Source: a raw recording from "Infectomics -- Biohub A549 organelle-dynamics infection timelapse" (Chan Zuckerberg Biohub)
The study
The archive films live A549 human lung adenocarcinoma cells carrying fluorescent reporters, in 3D over time on a combined label-free and light-sheet microscope, uninfected or infected with Zika or Dengue virus. With this marker there are 30 Zika fields and 6 uninfected fields.

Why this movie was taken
It is one field of a systematic collection on organelle dynamics during infection, not chosen for what it shows. Cells in well B3 received Zika virus at MOI 5. Left panel: fluorescence, green = TOMM20 (mitochondria), magenta = pAL17 (viral infection reporter). From general knowledge, not the record, such flavivirus sensors are anchored in the endoplasmic reticulum and move into the nucleus once cut by the viral protease. Right panel: label-free phase of the same field, one plane. 61 frames, 30 min apart, from 5 h to 35 h after infection (taking the archive's 'hours post perturbation' as the first frame); 0.227 µm per pixel. Fluorescence is a projection that may not span the whole cell depth, shown with gamma 0.7 and fixed contrast; the brightest parts can saturate. Bleaching, drift and focus are uncorrected. Virus addition precedes the movie.

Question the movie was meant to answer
Do the reporter's location and brightness, the mitochondria and cell shape change over these hours, and if so when and in which cells?

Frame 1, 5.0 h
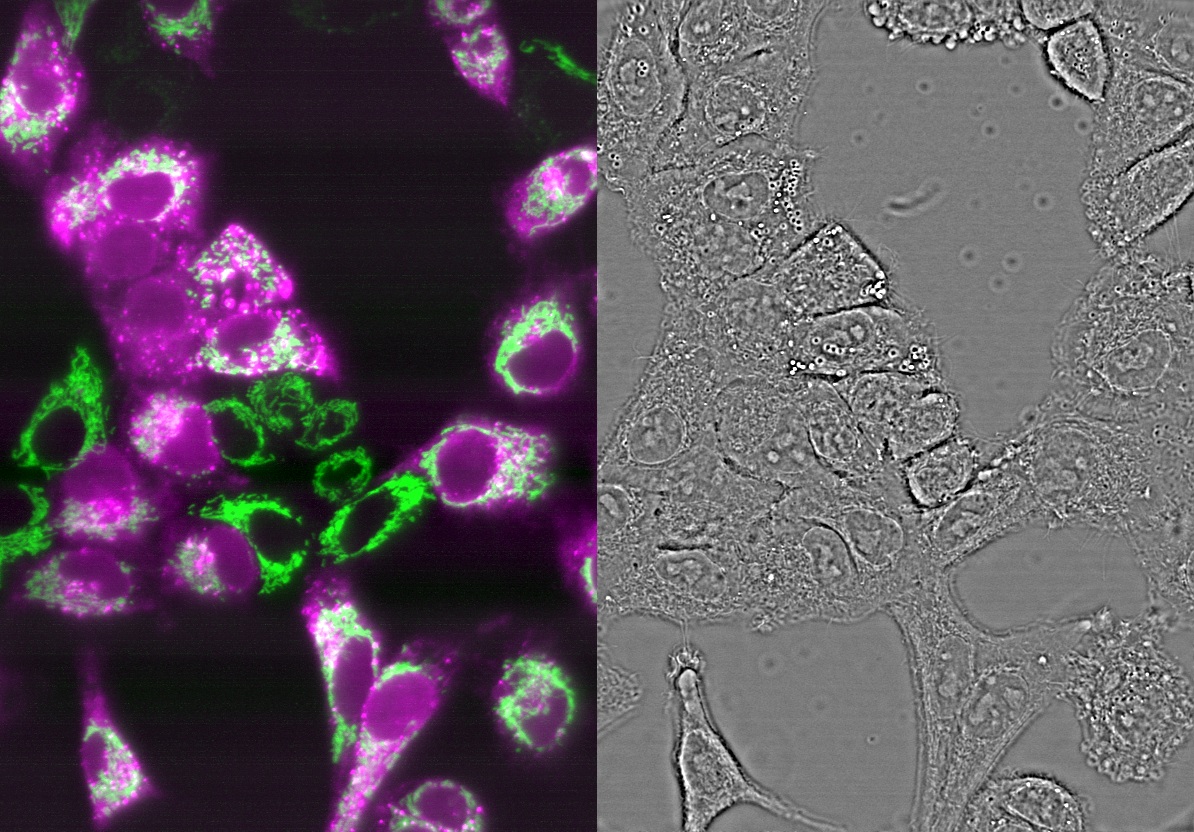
These A549 cells are epithelial cells spread in a loose colony with open space around it. TOMM20, an outer-membrane import receptor, marks mitochondria that normally fuse, divide and travel along microtubules. Zika enters by endocytosis, translates its genome as a polyprotein at the ER and cuts it with NS2B-3 protease. If pAL17 is the usual ER-anchored sensor, that cut should free it into the nucleus, so the experiment asks when each cell crosses that point and whether mitochondria and shape follow.

At 5 h most cells look healthy: they are flat and attached, with clear nuclei and nucleoli, and threadlike mitochondria wrap the nucleus. The population is a mosaic. A central cluster has TOMM20 but almost no pAL17, so it cannot report infection, while a few neighbours show pAL17 with little TOMM20. In several cells pAL17 already fills the nucleus smoothly; in others the nucleus is dimmer than the granular cytoplasm. In other flavivirus infections protease is scarce this early, so the nuclear signal is probably partly uncut or leaky baseline, though early cleavage remains possible. Two adjacent cells above that cluster have shorter, dotted mitochondria, bright pAL17 clumps and refractile vesicles, perhaps from stress or high expression. The meaningful test is therefore change within each cell.

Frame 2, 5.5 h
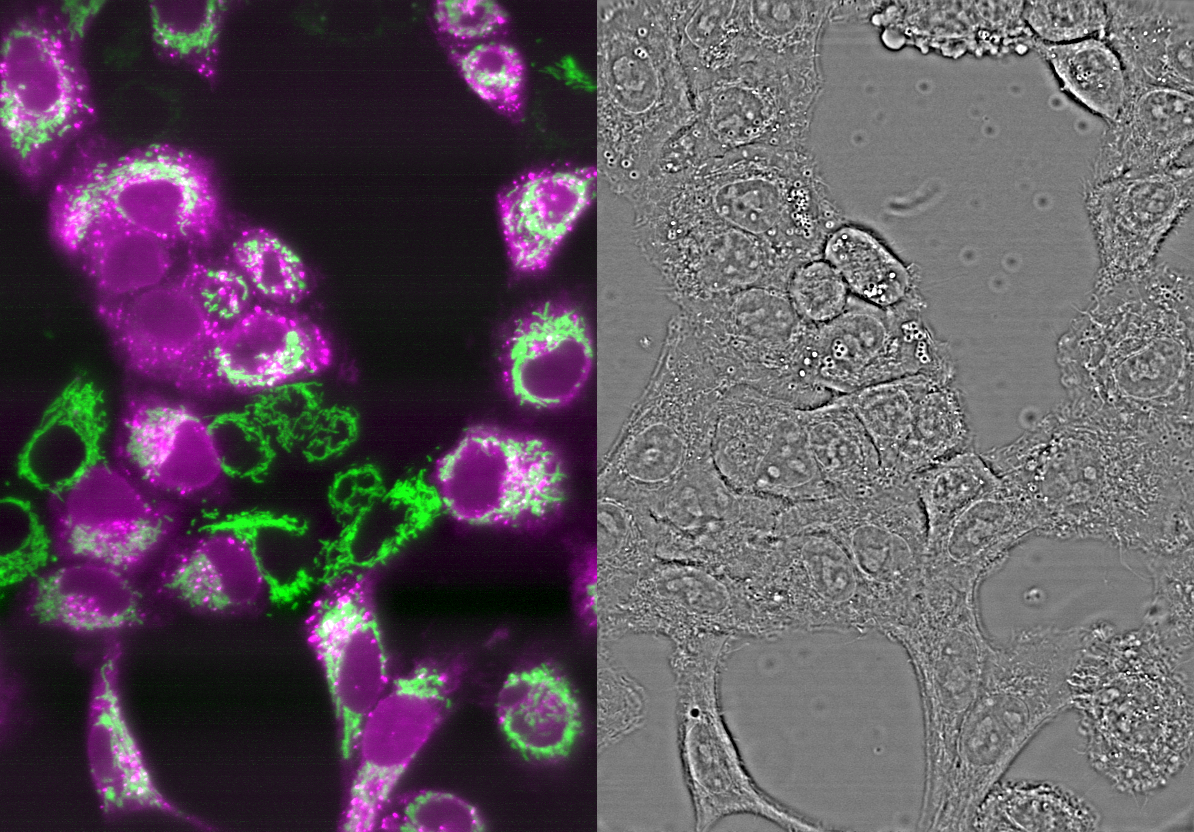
The most telling event is that one of the two vesicle-rich cells flagged at 5 h, the upper one, has resolved into two rounded, sharply bounded bodies, probably daughters of a division. At 5 h its mitochondria were already short and scattered and no nucleus was clear; in other cells, Drp1-driven fission breaks up mitochondria at mitosis so that both daughters inherit them, and here both bodies contain TOMM20 fragments and pAL17 clumps. That weakens my earlier reading of its dotted mitochondria as stress. The bodies are unequal, however, so abnormal rounding or shedding remains possible; re-spreading with clear nuclei would support division. Its lower neighbour stays attached, with an intact nucleus.

Elsewhere the colony is motile: the small TOMM20-only cells flatten and their networks loosen into threads, and the isolated tapered cell now reaches the colony edge. No cell clearly gains nuclear pAL17, so there is no new sign of protease activity.

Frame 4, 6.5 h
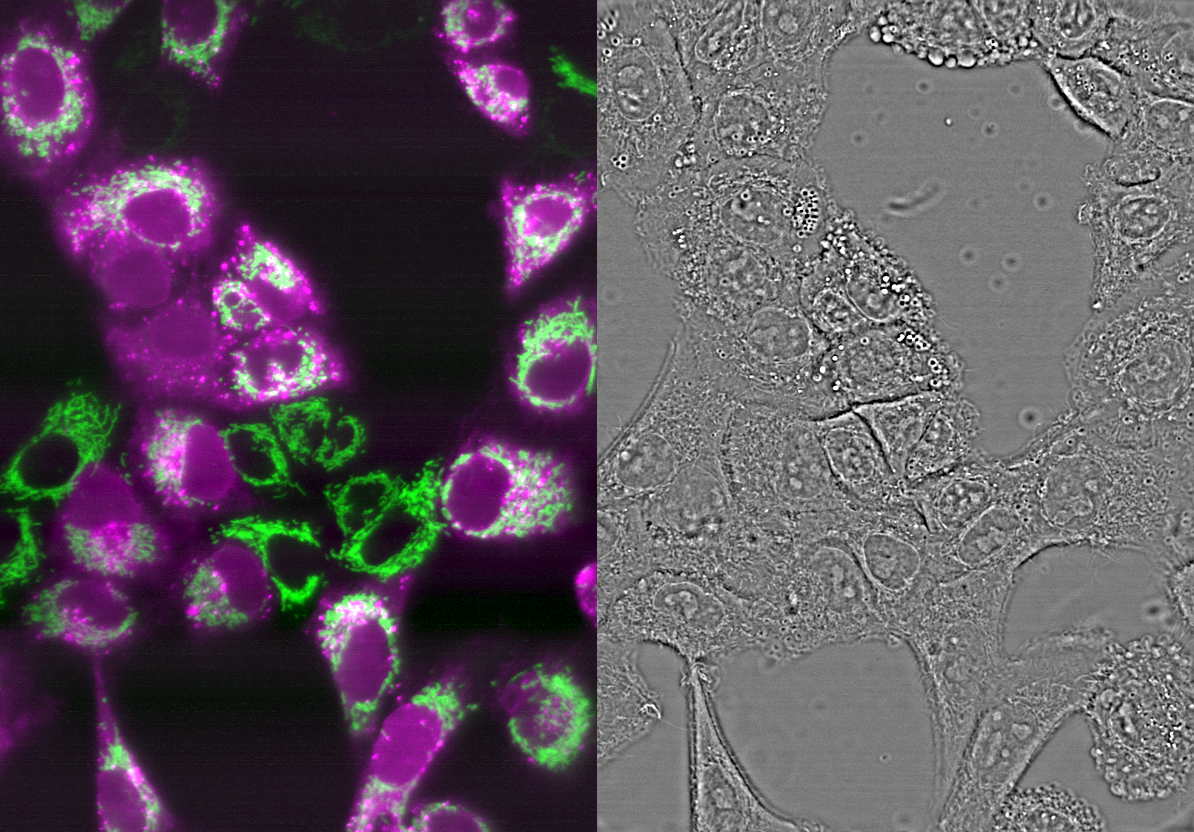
The suspected division now looks real: both rounded bodies have flattened back onto the substrate within half an hour, and by 6.5 h each shows a nuclear outline in phase. In dividing epithelial cells, falling cortical tension and renewed adhesion drive this re-spreading. TOMM20 fragments have gathered around the two nuclei, forming a tight ring in the smaller cell, as expected when interphase microtubules reorganise mitochondria. The daughters remain unequal, and the larger one carries most of the refractile vesicles and pAL17 clumps, so it probably inherited more of that cytoplasm. Completed division argues against shedding or death, but does not tell us whether the cell is infected.

The tapered cell moves its body away from the colony but stays tethered by a thin process, probably a slowly retracting tail. The TOMM20-only cells reshape while keeping threadlike networks. No established nucleus gains pAL17 clearly, so protease activity is still not evident.

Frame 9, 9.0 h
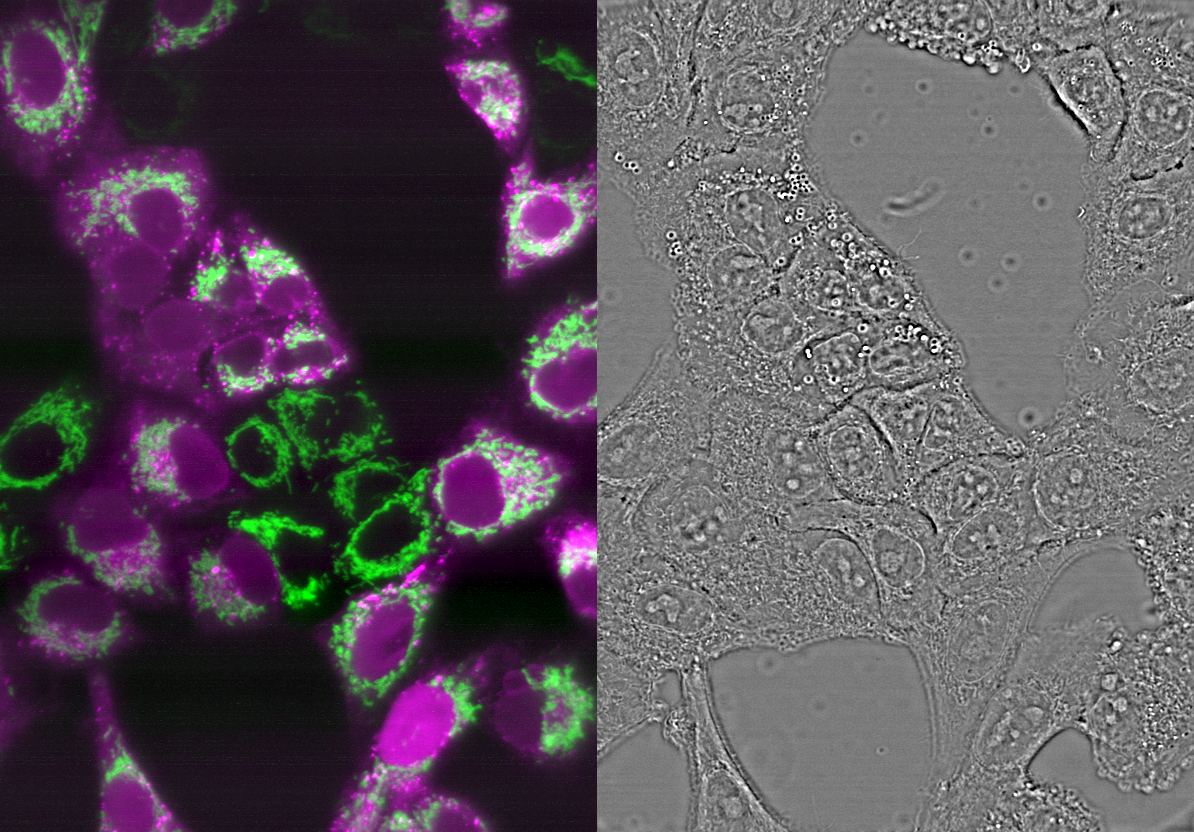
The lower vesicle-rich cell now divides, following its neighbour by about two hours: it rounds up at 7.0 h, is two bodies at 7.5 h, and by 9.0 h both daughters have flattened and show nuclei in phase. Short mitochondria ring each new nucleus, then spread unevenly, probably as interphase microtubules regrow. This cell's mitochondria were already dotted two hours before it rounded, so mitosis alone may not explain them, and my early suggestion of stress stays open.

The first real candidate for viral protease activity is the elongated cell near the lower edge. Its nucleus brightens in pAL17 by roughly half between 7 and 9 h, without yet reaching the recording limit, while the cell stays flat with visible nucleoli, which argues against simple thickening by rounding. If the sensor works as assumed, cut reporter is accumulating there, but rising expression could contribute. The field as a whole dims by about a fifth from 5 h, as uninfected fields of this dataset do, so that loss is probably bleaching and not sensor turnover. Most other reporter cells hold their distribution.

The rough-surfaced cell beside it polarises, its nucleus and mitochondria separating to opposite sides. TOMM20-only cells keep threadlike networks.

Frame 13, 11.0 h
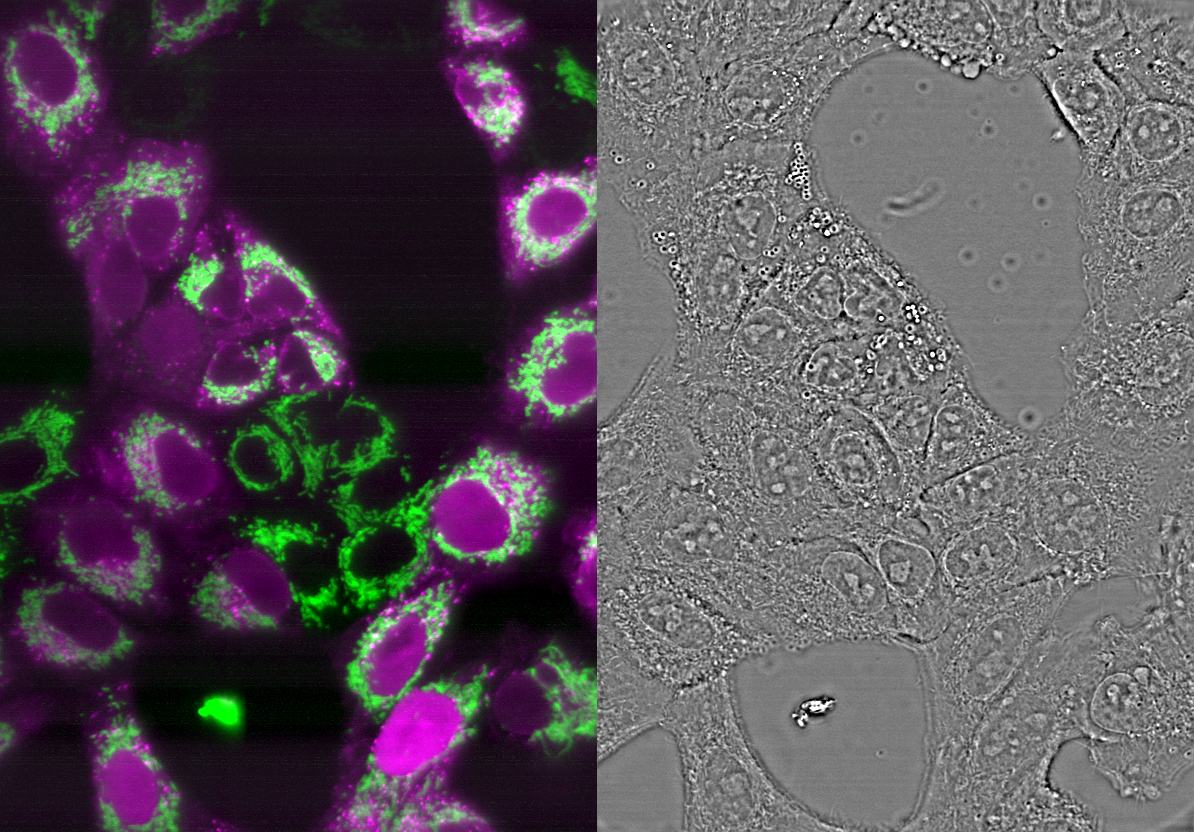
Nuclear pAL17 is now rising in a second group of cells, more modestly than in the first candidate. The large cell beside the TOMM20-only cluster gains about a third in its nucleus between 9 and 11 h while keeping granular cytoplasmic reporter, and the elongated cell just above the candidate gains about a fifth. Both rise while the field as a whole dims, which fits gradual release of cut sensor from the ER pool, but rising expression or a nucleus moving in depth would look similar. The timing is plausible: in dengue-infected cells a comparable ER-anchored sensor starts entering the nucleus at about 8 h [PMC9640912]. The candidate's nucleus still climbs, though more slowly than before 9 h.

None of these cells rounds up or loses its mitochondrial network, so if protease is active, it precedes visible damage. The tapered cell draws in its long process and broadens, narrowing the open space beside it. The rough-surfaced cell flattens into a thin sheet, and its mitochondria extend long threads by 11 h, as expected of renewed adhesion rather than decline. The daughters of the second division stay spread, one gathering its mitochondria into a cap. The bright, refractile body that appears in the open space at 11 h is probably drifting debris; no visible cell shed it.

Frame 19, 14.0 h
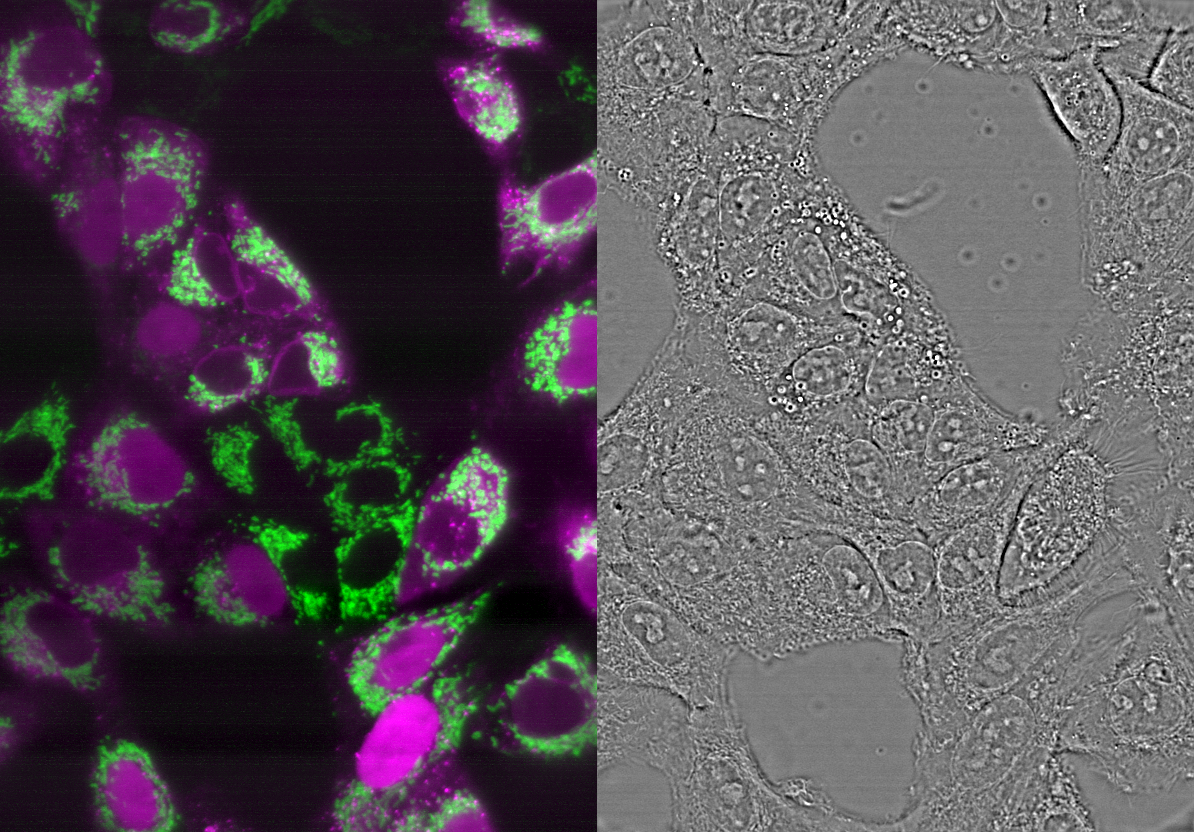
Nuclear pAL17 is now rising across much of the colony, not only in the first candidates. Since 11 h the nuclei of four reporter cells between the vesicle-rich daughters and the lower open space, and of the elongated cell above the candidate, have gained about a quarter to two-fifths, although the field as a whole dims. Few nuclei in uninfected fields of this dataset outshine their cytoplasm at this age, so a shared onset of sensor cleavage is the likeliest cause. The first candidate peaks, parts of its nucleus reaching the recording limit from 12 h.

The large reporter cell beside the TOMM20-only cluster shares this rise until 13.5 h, which keeps it an infection candidate, then probably enters mitosis. By 14 h its nuclear boundary is lost, reporter spreads through the body and TOMM20 fragments enter the former nuclear area. Phase shows a contracted, thickened body with retraction fibres. Nuclear envelope breakdown would release a soluble nuclear pool this abruptly, so the loss should not be read as protease activity ending. Contraction from injury remains possible until daughters or blebs appear.

In contrast, the vesicle-rich cells' daughters keep dim nuclei outlined by pAL17, as expected of uncut reporter in ER and nuclear envelope. The rough-surfaced cell draws its mitochondria into a perinuclear ring.

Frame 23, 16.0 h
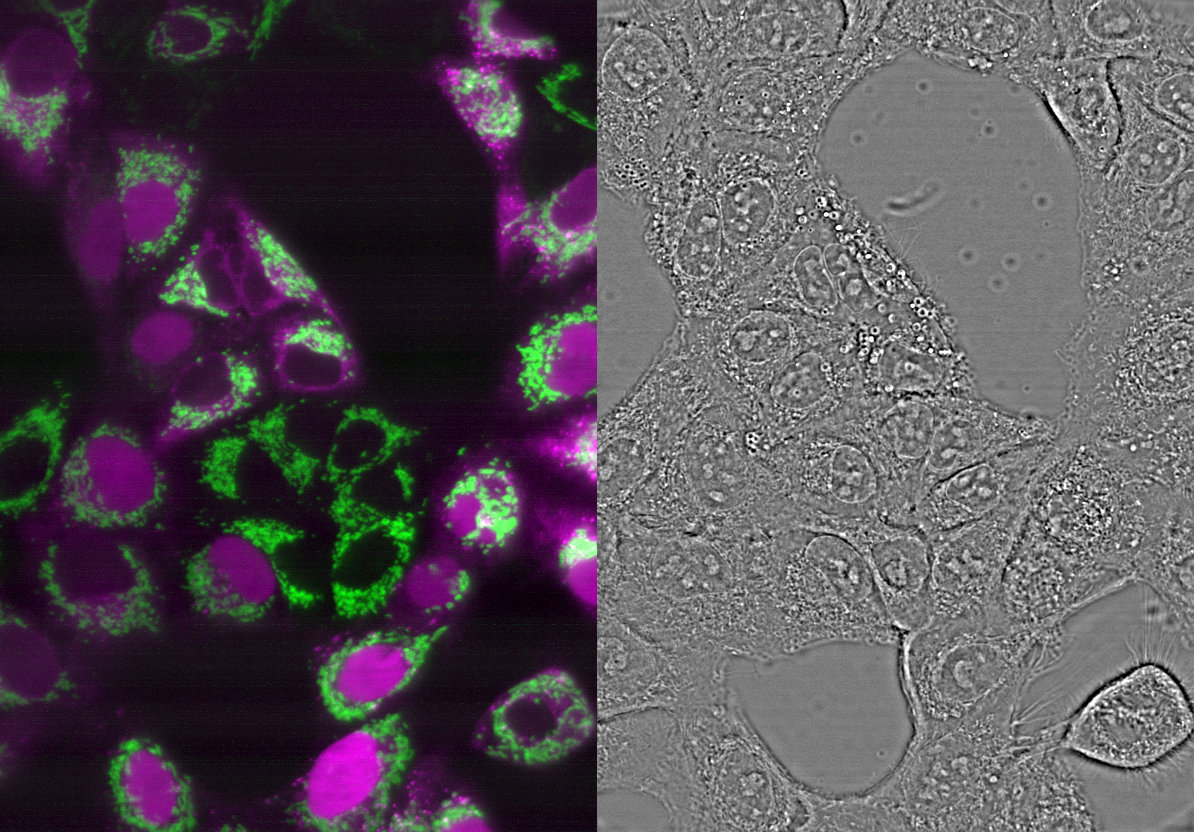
The reporter cell beside the TOMM20-only cluster completes mitosis, which rules out injury as the cause of its contraction. It is rounded with a plate-like bar in phase, probably aligned chromosomes, at 14.5 h, splits by 15.0 h, and both daughters re-spread by 15.5 h. Most mitochondria were already crowded to one side at 14.5 h, and the upper daughter receives nearly all of those visible in the projection, while the lower keeps a small group. By 16.0 h pAL17 is again concentrated in smooth nuclear areas in both, as expected if rebuilt envelopes re-import soluble reporter. That supports my reading of its earlier dispersal, but re-import does not show new cleavage.

Flat, undividing cells give better evidence of cleavage. Several reporter cells beside the TOMM20-only cluster and the vesicle-rich daughters gain nuclear pAL17 again since 14 h, until their nuclei match or exceed the granular cytoplasm; the elongated cell gains about a sixth. The first candidate stays attached and bright but has begun to fade from its peak. The vesicle-rich lineage stays reporter-poor.

The formerly rough-surfaced cell, whose nucleus is still dim, contracts abruptly between 15.5 and 16.0 h, leaving retraction fibres; its mitochondria ring an irregular reporter-poor core. It is probably entering mitosis too. Division continues without obvious cell death.

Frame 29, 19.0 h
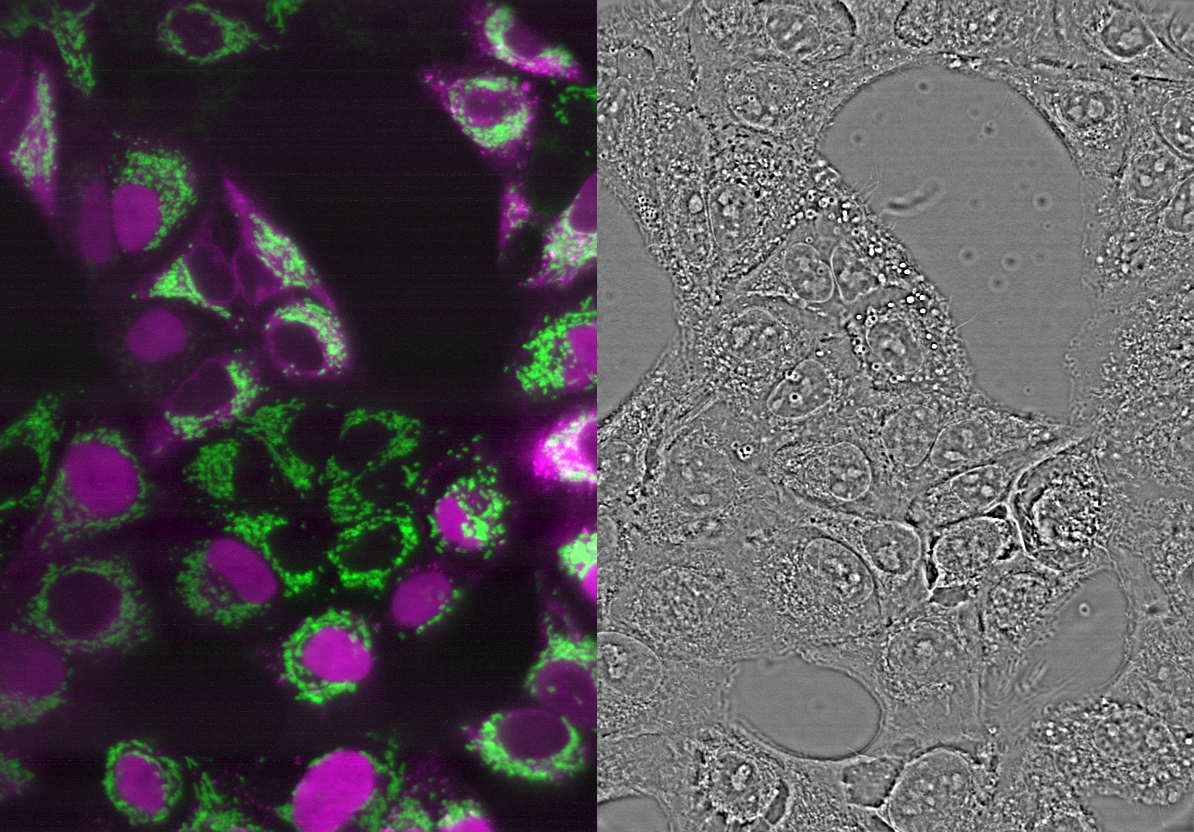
The formerly rough-surfaced cell completes mitosis, forming two lobed, briefly blebbing bodies at 16.5 h that re-spread by 17.0 h with mitochondria ringing each nucleus. The upper daughter shows somewhat more nuclear pAL17 than the lower, though both nuclei stay dimmer than their cytoplasm.

The spread of nuclear reporter now levels off: the cells that gained it since 11 h hold it, with little granular cytoplasmic pAL17 left, as expected of a largely cut sensor pool. The first candidate is dimming.

Adhesion is weakening locally. From 17.0 h the mitochondria-rich daughter of the previous division and an adjoining TOMM20-only cell draw in sharp borders, with gaps still open at 19.0 h. That daughter's mitochondria scatter into dots, and reporter-poor bodies indent its nuclear signal, perhaps vacuoles or an abnormally rebuilt nucleus. Zika causes vacuoles in neural progenitors [PMC9555206], but faulty division or pulling by neighbours could also explain this. The formerly tapered cell, whose nucleus is reporter-rich, also draws in a sharp border.

Mitochondria in the retracting TOMM20-only cell shorten, but without reporter its infection is unreadable. The first candidate acquires sharper edges by 19.0 h. Above it, the elongated cell loses its taper, its mitochondria encircling a rounder, still reporter-rich nucleus. No cell visibly dies.

